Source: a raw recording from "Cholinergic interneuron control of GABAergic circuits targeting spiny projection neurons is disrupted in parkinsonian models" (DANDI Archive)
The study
Cholinergic interneurons release acetylcholine in the striatum, where it acts on GABAergic interneurons that regulate spiny projection neurons. The authors compare this circuit in control and Parkinson's-model mice.

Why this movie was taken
It is one of many repeated trials measuring electrically evoked acetylcholine release in both groups; it was not chosen for what it shows. It is a live 280 µm sagittal slice from a male C57BL/6 Parkinson's-model mouse (keyword: dopamine depletion; mouse 2, slice 2, field 2, trial 2). The session ID appears to indicate no added drug, but this is not spelled out. Two-photon imaging (920 nm) of GRAB-ACh3.0, a membrane sensor that brightens on binding extracellular acetylcholine. Left: fluorescence. Right: dF/F against the 3 s before the pulse, -20% (black) to +150% (white). The field is a disc 50 µm across; black corners and central dot are unscanned. 204 frames, about 0.05 s apart, 0 to 10.43 s. One electrical pulse is logged at 4.95 s, from a bipolar electrode outside the field. Frames are smoothed in time (1-2-1) and space; motion and bleaching are uncorrected. Fine flicker is photon noise. Left contrast is set per movie; the picture may be rotated or mirrored.

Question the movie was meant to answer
Does sensor fluorescence change around a single electrical pulse in this field, and if so when, where, by how much and for how long?

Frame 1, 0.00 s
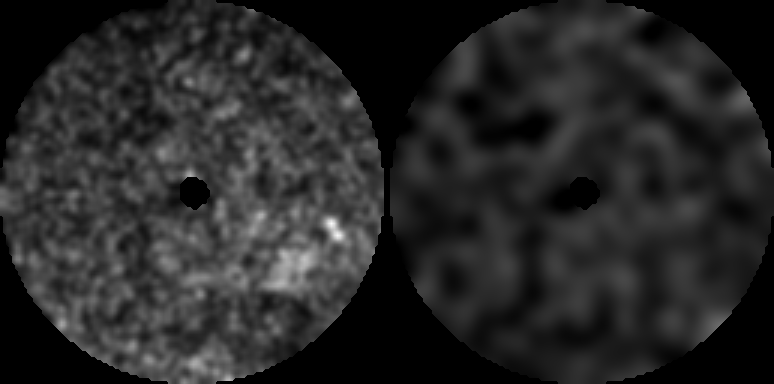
This slice holds striatal neuropil, a dense felt of spiny projection neuron dendrites, interneuron processes and axons. Most of its acetylcholine comes from cholinergic interneurons, which are only about 1-2% of striatal neurons but have very heavily branched axons. From other work, many of these cells fire on their own in slices, and acetylcholinesterase clears what they release quickly. The transmitter acts on muscarinic receptors and on nicotinic receptors, including those on GABAergic interneurons that restrain projection neurons. Dopamine normally brakes the cholinergic cells through D2 receptors, so its depletion here may alter release. GRAB-ACh3.0 sits on cell membranes, built on a muscarinic receptor scaffold, and reports extracellular acetylcholine around them. The coming pulse should depolarise cholinergic axons and test how much they can release together.

Now, almost five seconds before the pulse, the tissue is at rest: sensor-bearing membranes give a fine-grained glow across the field, and dF/F stays near baseline with only weak mottling, probably mostly photon noise. A brighter patch and a small intense spot in the raw signal have no matching rise in dF/F, so they probably mark denser sensor membrane or autofluorescence rather than local release. Ongoing tonic acetylcholine could be contained in this baseline, but one frame cannot reveal it.

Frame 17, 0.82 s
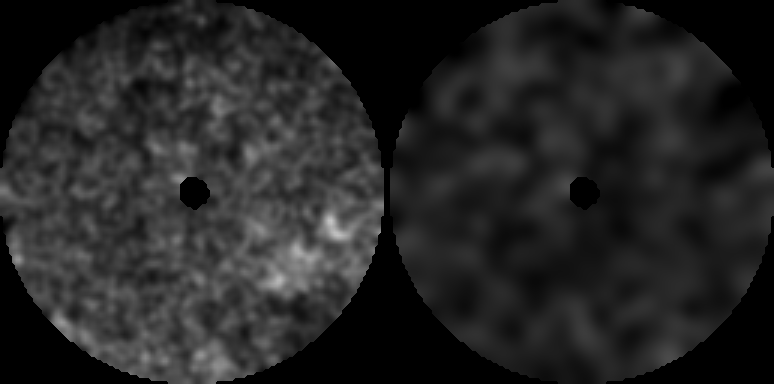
The cholinergic axons in this field show no resolvable release event over these 0.8 s, and extracellular acetylcholine stays at its resting level as far as the sensor can tell. The faint dF/F mottling rearranges from moment to moment without any patch persisting, growing or spreading, which fits photon noise better than transmitter: a real release would probably outlast a single frame, because GRAB-ACh3.0 takes a sizeable fraction of a second or longer to dim after acetylcholine is cleared.

The brighter patch and its neighbouring intense spot keep their places and still have no lasting dF/F counterpart, supporting the earlier reading of dense sensor membrane or autofluorescence. A flat trace does not mean the interneurons are silent. Steady firing balanced by acetylcholinesterase would be absorbed into the baseline, and small releases from single varicosities could hide beneath the noise.

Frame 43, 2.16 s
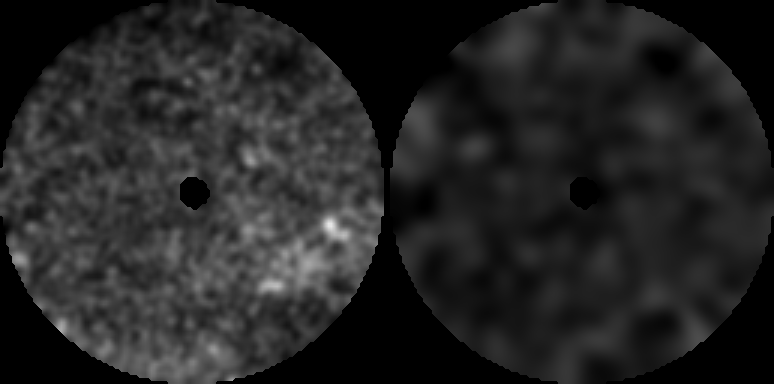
The cholinergic axons stay without any resolvable release event for another 1.3 s, so the resting state holds. From other work, these interneurons often fire at a few spikes per second in slices, so active axons crossing this field would probably have fired at least once in this interval. The absence of a shared burst or pause in dF/F argues against large synchronous activity here, but not against scattered, unsynchronised firing, whose small releases would blend into a steady level or be lost in the noise.

The dF/F patches still come and go without persisting, while the brighter membrane patch and its intense spot stay in place. Sensor signal does sink slowly across the whole field, from about 3% above the reference level in the first second to within 1% of it by 2 s. A decline this slow and uniform is probably bleaching, which was not corrected, rather than a fall in tonic acetylcholine, although the movie alone cannot exclude a small one.

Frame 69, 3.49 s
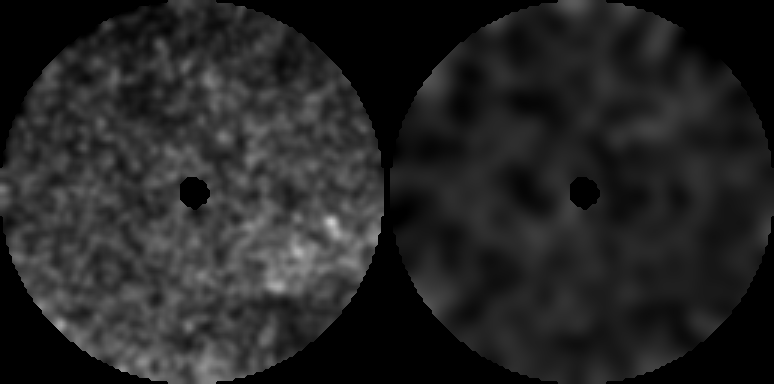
The cholinergic axons stay at rest for another 1.3 s, with no shared rise or fall in sensor signal and no local patch that persists or spreads. The largest dF/F excursions lie mostly where the neuropil is dimmer and reshuffle between frames, as photon noise would where resting fluorescence is low. The denser membrane patch and its intense spot stay put, so the tissue shows no obvious drift.

This interval falls within the reference window, so an average near zero is partly built in; the informative point is the lack of a sustained swing within it. In other striatal work, cholinergic cells carry muscarinic autoreceptors through which their own acetylcholine slows their firing and regulates release (PMC4801847). With no detectable population burst here, the terminals are probably not under strong feedback from a recent large release, although ongoing unsynchronised firing could still hold some of them below full capacity.

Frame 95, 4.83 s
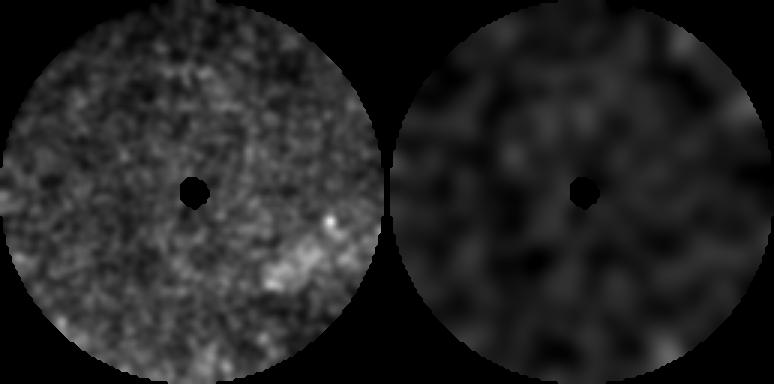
The cholinergic axons remain at rest up to about 0.1 s before the pulse, with no field-wide rise or fall in sensor signal and no local release site that persists. Small dark dF/F patches near the centre and in the adjoining neuropil are gone or have shifted by the next sampled moment, about 0.2 s later. A real local drop in acetylcholine would probably fade in and out more slowly, because the sensor has to unbind its ligand, so these dips fit photon noise. The denser membrane patch and its intense spot hold their place, so tissue drift is unlikely to imitate release.

The frame's temporal smoothing does not reach the pulse, so this is still the unstimulated state. Any tonic acetylcholine already occupying the sensor is built into this baseline. A rise after the pulse would therefore report acetylcholine added above that unknown level, not its absolute concentration.

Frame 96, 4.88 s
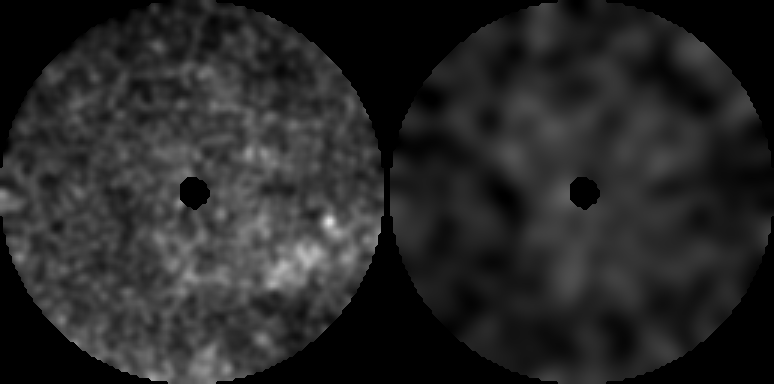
The cholinergic axons have not yet been stimulated at this frame's own time, about 0.07 s before the logged pulse, yet sensor signal is already raised across the central neuropil. It averages about +14% there, against a frame-to-frame scatter of only about 2% at rest, while the rim stays at baseline, so this is too large and too coherent for photon noise. Temporal smoothing mixes a quarter of the next scan into this frame, and that scan probably straddles the pulse. The rise is therefore probably the leading edge of evoked acetylcholine, and it should not be read as spontaneous release anticipating the stimulus.

If axons have begun to release acetylcholine, the sensor should brighten strongly in the next frames and stay bright. A central start would not by itself locate release sites, because different parts of the field are scanned at slightly different times.

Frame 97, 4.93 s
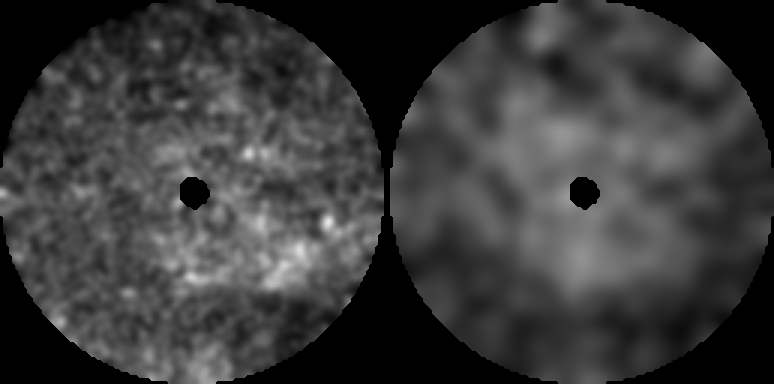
The cholinergic axons now appear to have begun releasing acetylcholine in response to the pulse. Sensor signal climbs over most of the field within one frame, to roughly +40 to +60% across the central neuropil but only about +17% at the rim, well beyond the earlier flicker. The resting mottling reshuffled, whereas this rise builds on the central increase at 4.88 s, supporting that increase as smoothing bleed-through from the response. The nominal time just precedes the logged pulse, but the scan probably straddles it and smoothing adds part of the next frame, so true onset cannot be timed within about 0.05 s.

The pulse probably fires many axons directly, opening calcium channels and releasing vesicles from varicosities within milliseconds; sensor activation is slower, so the peak should follow. Broad brightening suggests many release sites with overlapping acetylcholine clouds. The same centre-before-rim pattern appears in other slices, including one from a control mouse, so the rim was probably scanned before the pulse and the central bias does not show outward spread. The dense membrane patch does not stand out in dF/F.

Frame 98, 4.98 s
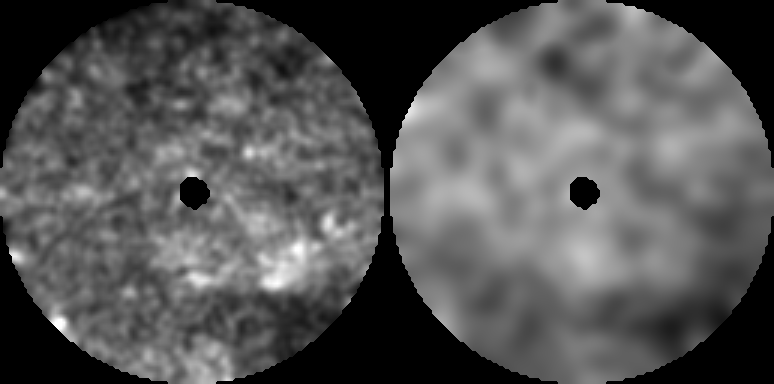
The cholinergic axons' evoked acetylcholine now reaches sensor across nearly the whole field: dF/F climbs to about +50 to +75% over the middle half of the neuropil, near +76% in the centre. The formerly weak rim shows the largest gain, from about +17 to +54%, which supports scan timing, rather than outward diffusion, as the source of the earlier central bias. Release from many varicosities, probably fired together by the pulse, would fill a 50 µm field this evenly. Acetylcholinesterase is probably already clearing transmitter while the slower sensor is still activating, so a rising signal need not mean continuing release.

The dense patch brightens in the raw signal and shares the dF/F rise, so it probably contains functional sensor membrane rather than autofluorescence alone. A rim pocket beyond it stays near +10%, within its own noise. It is dim in the raw signal, so it could be sensor-poor tissue such as a cell body or vessel, or noise, rather than a release-free zone; dim tissue is also deliberately damped in the dF/F display.

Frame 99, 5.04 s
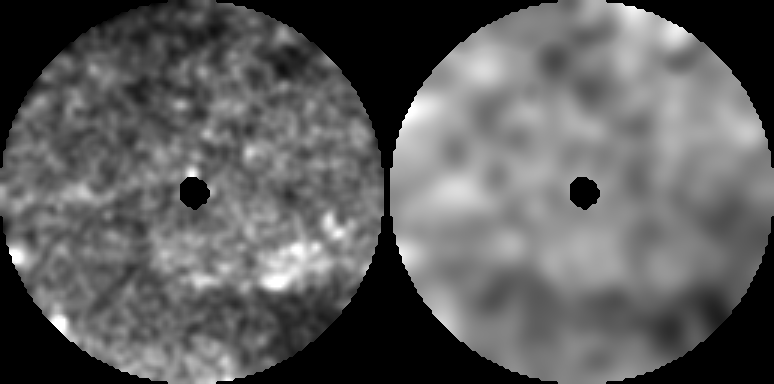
The evoked acetylcholine response reaches its peak, about 0.09 s after the pulse. Sensor signal averages about +71%, between +60 and +85% over the middle half of the neuropil, after a further gain that lies mainly toward the rim. The cholinergic axons have probably finished their synchronous release by now, since a single pulse triggers vesicle fusion for only milliseconds. The signal would then reflect sensor still holding acetylcholine while acetylcholinesterase clears the free transmitter, although slower asynchronous release or further firing cannot be excluded.

Small hot and cool patches rearrange within the raised signal, so they do not mark individual release sites; the hottest lie near the rim, where noise is larger. The weak pocket beyond the dense membrane patch is the low end of a band that reaches only about 60% of the field's response. The pocket itself is dim and may be sensor-poor, but the rest of the band is about as bright at rest as the field, so it needs another explanation, such as unresponsive sensor or less local release. The dense patch stays bright in the raw signal but responds no more strongly than its neighbours, consistent with more sensor there rather than more acetylcholine.

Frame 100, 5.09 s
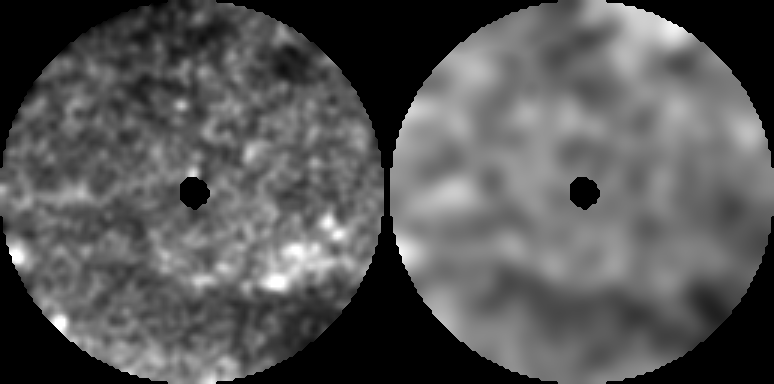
The acetylcholine response has passed its peak and begun to decline, about 0.14 s after the pulse. Sensor signal slips by about 10 percentage points but remains near +50 to +75% over the middle half of the neuropil, so this fall is gentler than the rise. Acetylcholinesterase has probably already removed much of the free transmitter, leaving the sensor to release its bound acetylcholine more slowly; a small late release could also be prolonging the signal. Smoothing rounds the top of the response, so this first step probably understates how fast the decline is.

A few stronger patches survive from the previous frame, but temporal smoothing makes neighbouring frames share data, so this does not establish them as release hot spots. The weak pocket beyond the dense membrane patch belongs to a broader low band along that side of the field. The band stands at about 60% of the field's response, the same share as one frame ago, so earlier decay there is unlikely; sparser responsive sensor or less local release fits better, and this frame cannot separate those two.

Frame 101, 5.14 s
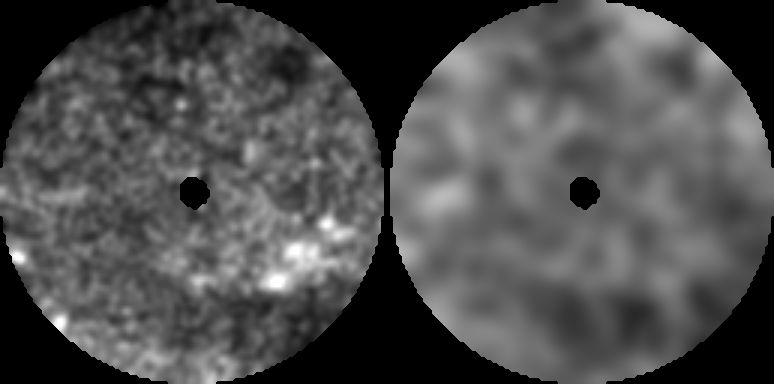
The acetylcholine response is now clearly declining, which confirms that the peak came within about 0.1 s of the pulse. Sensor signal falls by another 10 to 20 percentage points to roughly +45 to +65% over most of the neuropil, so about a third of the peak has gone in 0.1 s. A drop this quick suggests that acetylcholinesterase has already lowered free transmitter substantially and that sensor is shedding its ligand faster than any continuing release can refill it. Residual release could still be slowing the fall.

Centre and rim dim together, with no front sweeping across, as expected if clearance acts locally throughout the neuropil rather than acetylcholine draining out of the field. Several stronger patches fade in place, one toward the rim still clearly above its surroundings, but shared smoothing again limits what their persistence means. The low band beyond the dense membrane patch falls too, so it does respond, only weakly; its cause remains open.

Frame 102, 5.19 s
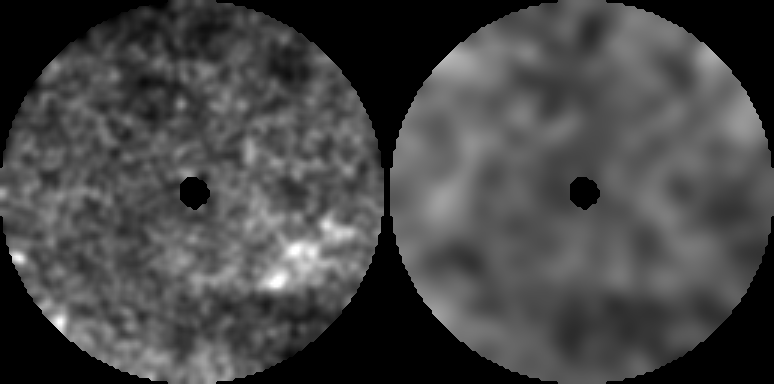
The neuropil keeps clearing its evoked acetylcholine. Sensor signal drops by roughly another 10 percentage points, to about +30 to +50% over most of the field, so about 40% of the peak response has gone by 0.24 s after the pulse. Acetylcholinesterase has probably hydrolysed most of the free transmitter, with the remaining glow mainly sensor that has not yet let go of its ligand. Unbinding sets a floor on how fast the signal can fall, so actual acetylcholine has probably dropped further than dF/F suggests. No second rise appears, which argues against a large rebound burst in the cholinergic axons so far.

The centre now reads lower than the outermost rim, about +36% against +47%. The centre brightened first because it is scanned later within each frame, and that same lag would make it look further along the decay, so this need not mean slower clearance at the rim. The stronger patches toward that rim blur and fade without spreading, and the low band beyond the dense membrane patch stays weakest.

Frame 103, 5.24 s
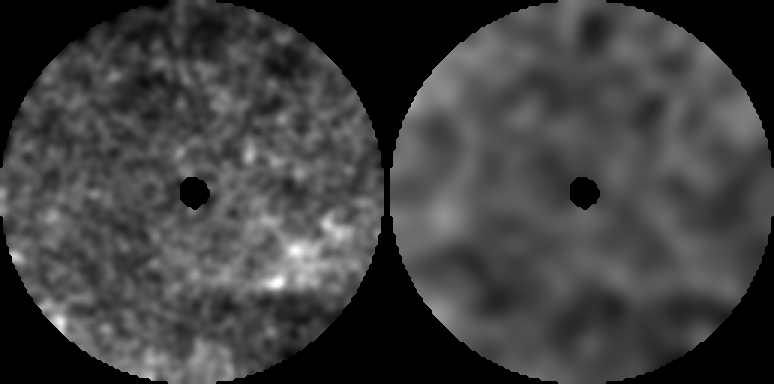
The neuropil continues to clear its evoked acetylcholine, but the fall is becoming gentler. Sensor signal slips by perhaps 5 to 10 percentage points to about +25 to +40% over most of the field, still above the resting level roughly 0.3 s after the pulse. A slowing decline is what a roughly exponential process would give, such as sensor shedding its last bound ligand after acetylcholinesterase has removed most free transmitter. A small continuing release, or acetylcholine diffusing in from neighbouring stimulated tissue, could produce a similar tail.

The short curved patch near the centre weakens and breaks up, and the strong patch at the nearby rim dims in place, so neither behaves like a lasting release site. Parts of the low band beyond the dense membrane patch are now near baseline. Because that band also peaked low, this need not mean faster clearance there. The dense patch itself still shows no separate time course.

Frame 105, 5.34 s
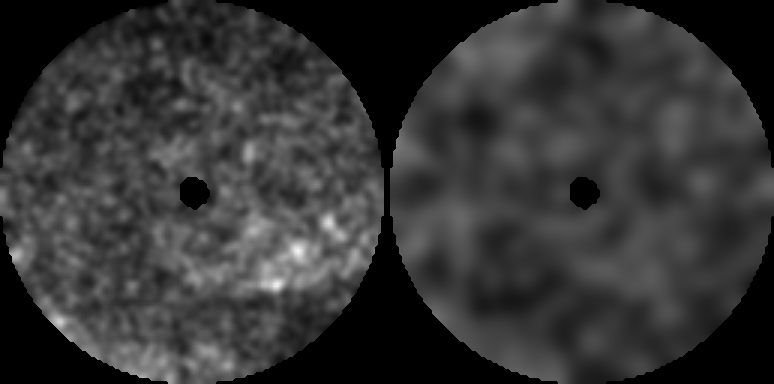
The neuropil is still clearing its evoked acetylcholine, and sensor signal eases over 0.1 s to roughly +15 to +30% over most of the field, perhaps a quarter of its peak. At about 0.4 s after the pulse the signal remains above rest, so some sensor probably still holds ligand, though weak ongoing release could contribute to this tail.

The low band beyond the dense membrane patch now stands out less because its neighbours have dimmed toward it. That fits a weaker response there better than a separate, longer-lasting one. The stronger rim patches fade into the general level, while small dips and peaks reshuffle, as noise would.

The cholinergic axons show no second wave of release. In other striatal work, acetylcholine restrains these cells through muscarinic autoreceptors and through nicotinic excitation of GABAergic interneurons. Such feedback could be limiting further release here, but a single pulse giving a single volley would look the same.

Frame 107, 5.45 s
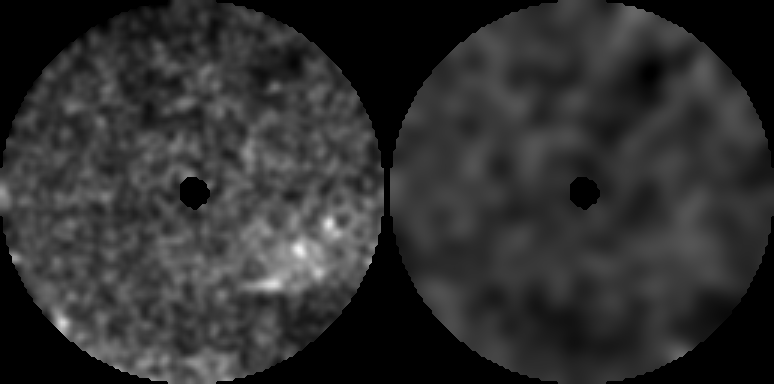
The neuropil has cleared most of its evoked acetylcholine. Over this 0.1 s, sensor signal eases to roughly +10 to +20% across most of the field, perhaps a fifth of its peak, about 0.5 s after the pulse. Since the peak, the signal has lost about two-thirds of its height every quarter second or so. Dimming times of 0.9 to 3.7 s have been reported for this sensor (PMC9363114), so the sensor in this tissue must let go of its ligand faster than that. The rate combines acetylcholinesterase clearance with ligand unbinding, and the movie cannot separate them.

A dip in the dim neuropil toward the rim deepens over two frames to below baseline. It lies where resting fluorescence is low and neighbouring frames share data, so it is probably noise rather than a local loss of tonic acetylcholine. The neuropil around the dense membrane patch stays slightly above its surroundings, but within the mottling. The low band beyond it is near baseline. The cholinergic axons still show no second wave of release.

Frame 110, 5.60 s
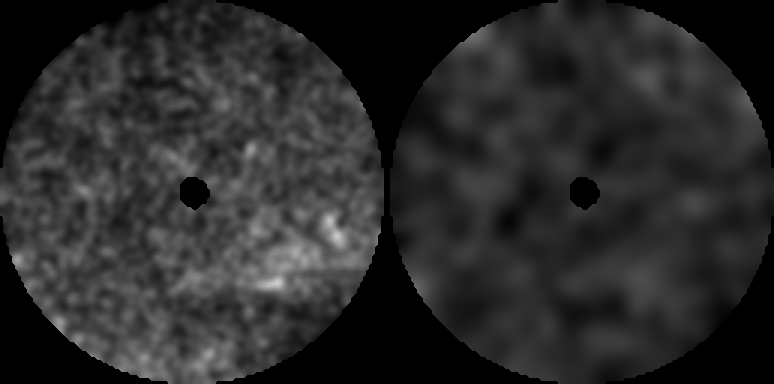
The neuropil has almost returned to its resting acetylcholine level. Sensor signal eases to roughly +5 to +15% over most of the field about 0.65 s after the pulse, averaging +8% and close to the earlier mottling. The decline is now shallow, as expected when acetylcholinesterase has removed nearly all the evoked transmitter and the last occupied sensors are letting go. A faint diffuse excess remains, probably from slow unbinding, with slight ongoing release also possible.

The dip toward the rim fills within 0.05 to 0.1 s and is then mildly positive nearby, supporting noise rather than a local loss of tonic acetylcholine. Another dip beside the centre forms and weakens just as quickly. The intense spot in the dense membrane patch looks fainter in this frame, but no fainter than in some frames at rest, and dF/F has no matching hole, so it is not evidence of local clearance. The cholinergic axons still show no second wave of release.

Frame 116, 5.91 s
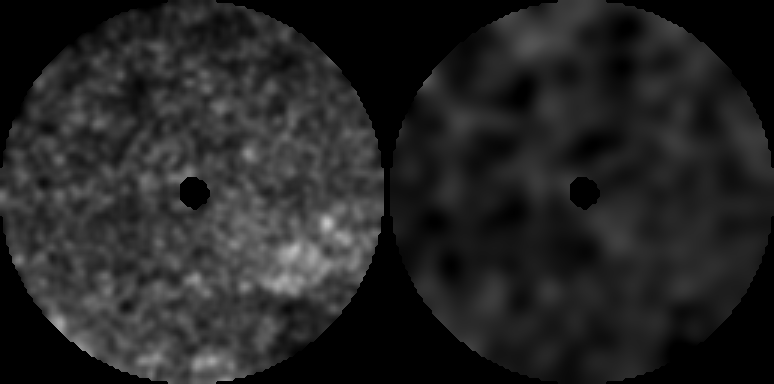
The neuropil has now cleared essentially all of the acetylcholine released by the pulse. Over 0.3 s the last diffuse excess fades, leaving sensor signal averaging within about 1% of rest across the field about 0.95 s after the pulse. The occupied sensors have probably released their ligand, and any ongoing tonic release is again hidden in the baseline. One exception is a dim area of neuropil about 9 µm wide along the rim away from the dense patch, which stays roughly 8 to 10% up. That could be slow local acetylcholine or a slight shift of the tissue.

In other work, cholinergic interneurons can pause after synchronous activation, which might lower tonic acetylcholine. Several dips go below baseline, including one beside the centre lasting about three frames, but they are patchy and temporal smoothing shares data between them, so they do not establish a pause.

The dense membrane patch looks different near 5.75 s, without a matching release-like rise in dF/F, but the change is no larger than its usual frame-to-frame scatter. The low pocket at the rim beyond it lasts only about a quarter of a second in dim tissue, so it is probably noise.

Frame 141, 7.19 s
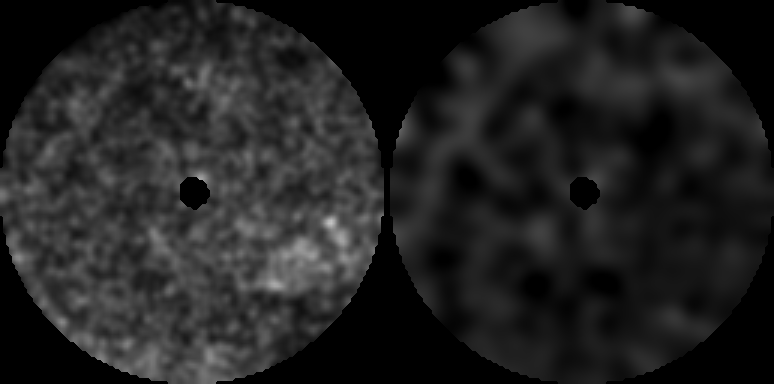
The neuropil stays at rest from about 1 to 2.2 s after the pulse over most of the field: the cholinergic axons show no second volley, and sensor signal neither climbs again nor dips across the field. At the decay rate seen earlier, almost no evoked signal should remain, so the baseline probably again reflects whatever tonic acetylcholine was present before. The lack of a sustained shared drop argues against a deep, prolonged pause with a large effect on sensor, but if tonic occupancy is low, even complete silence could go unseen.

The dim area along the rim stays about 9 to 10% up throughout this interval, longer than the sensor's decay here would hold a leftover of the pulse. Two brighter patches within it at 6.58 s are gone 0.2 s later, and the branching pattern at 7.19 s was absent at 6.99 s, so those shapes fit noise. The slower raised level beneath them is not noise: it could be continuing local release, or a slight tissue or focus shift bringing brighter membrane into view. The intense spot and dense membrane patch remain in place.

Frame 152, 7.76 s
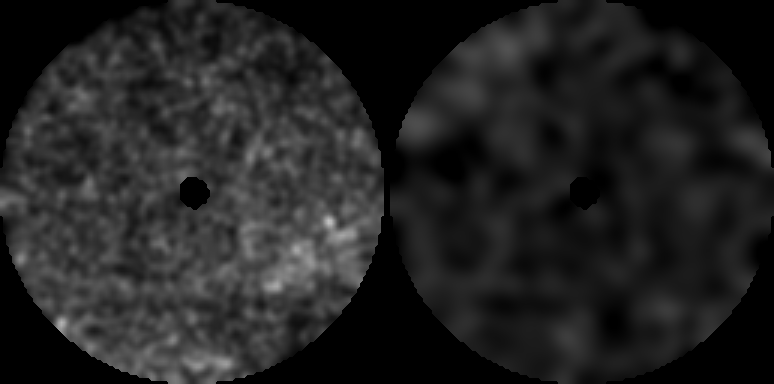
The neuropil stays at rest from about 2.2 to 2.8 s after the pulse, with no further volley from the cholinergic axons and no sustained rise or dip in sensor signal across the field. The branching pattern at 7.19 s has lost its shape 0.1 s later. At the decay rate seen after the pulse, a real acetylcholine signal should have kept well over half its height for that long, so this supports noise. The individual bright patches along the dim rim change from frame to frame, but the area as a whole still sits about 10% above the field, as it has since the response ended. That persistence is more than noise; slow local acetylcholine and a small tissue or focus shift both remain possible.

The dense membrane patch and its intense spot hold their place. The sensor is therefore probably free to report again, but that does not show the terminals have recovered. Earlier release could depress the next in this circuit (PMC6220583), and only a second pulse could test that here.

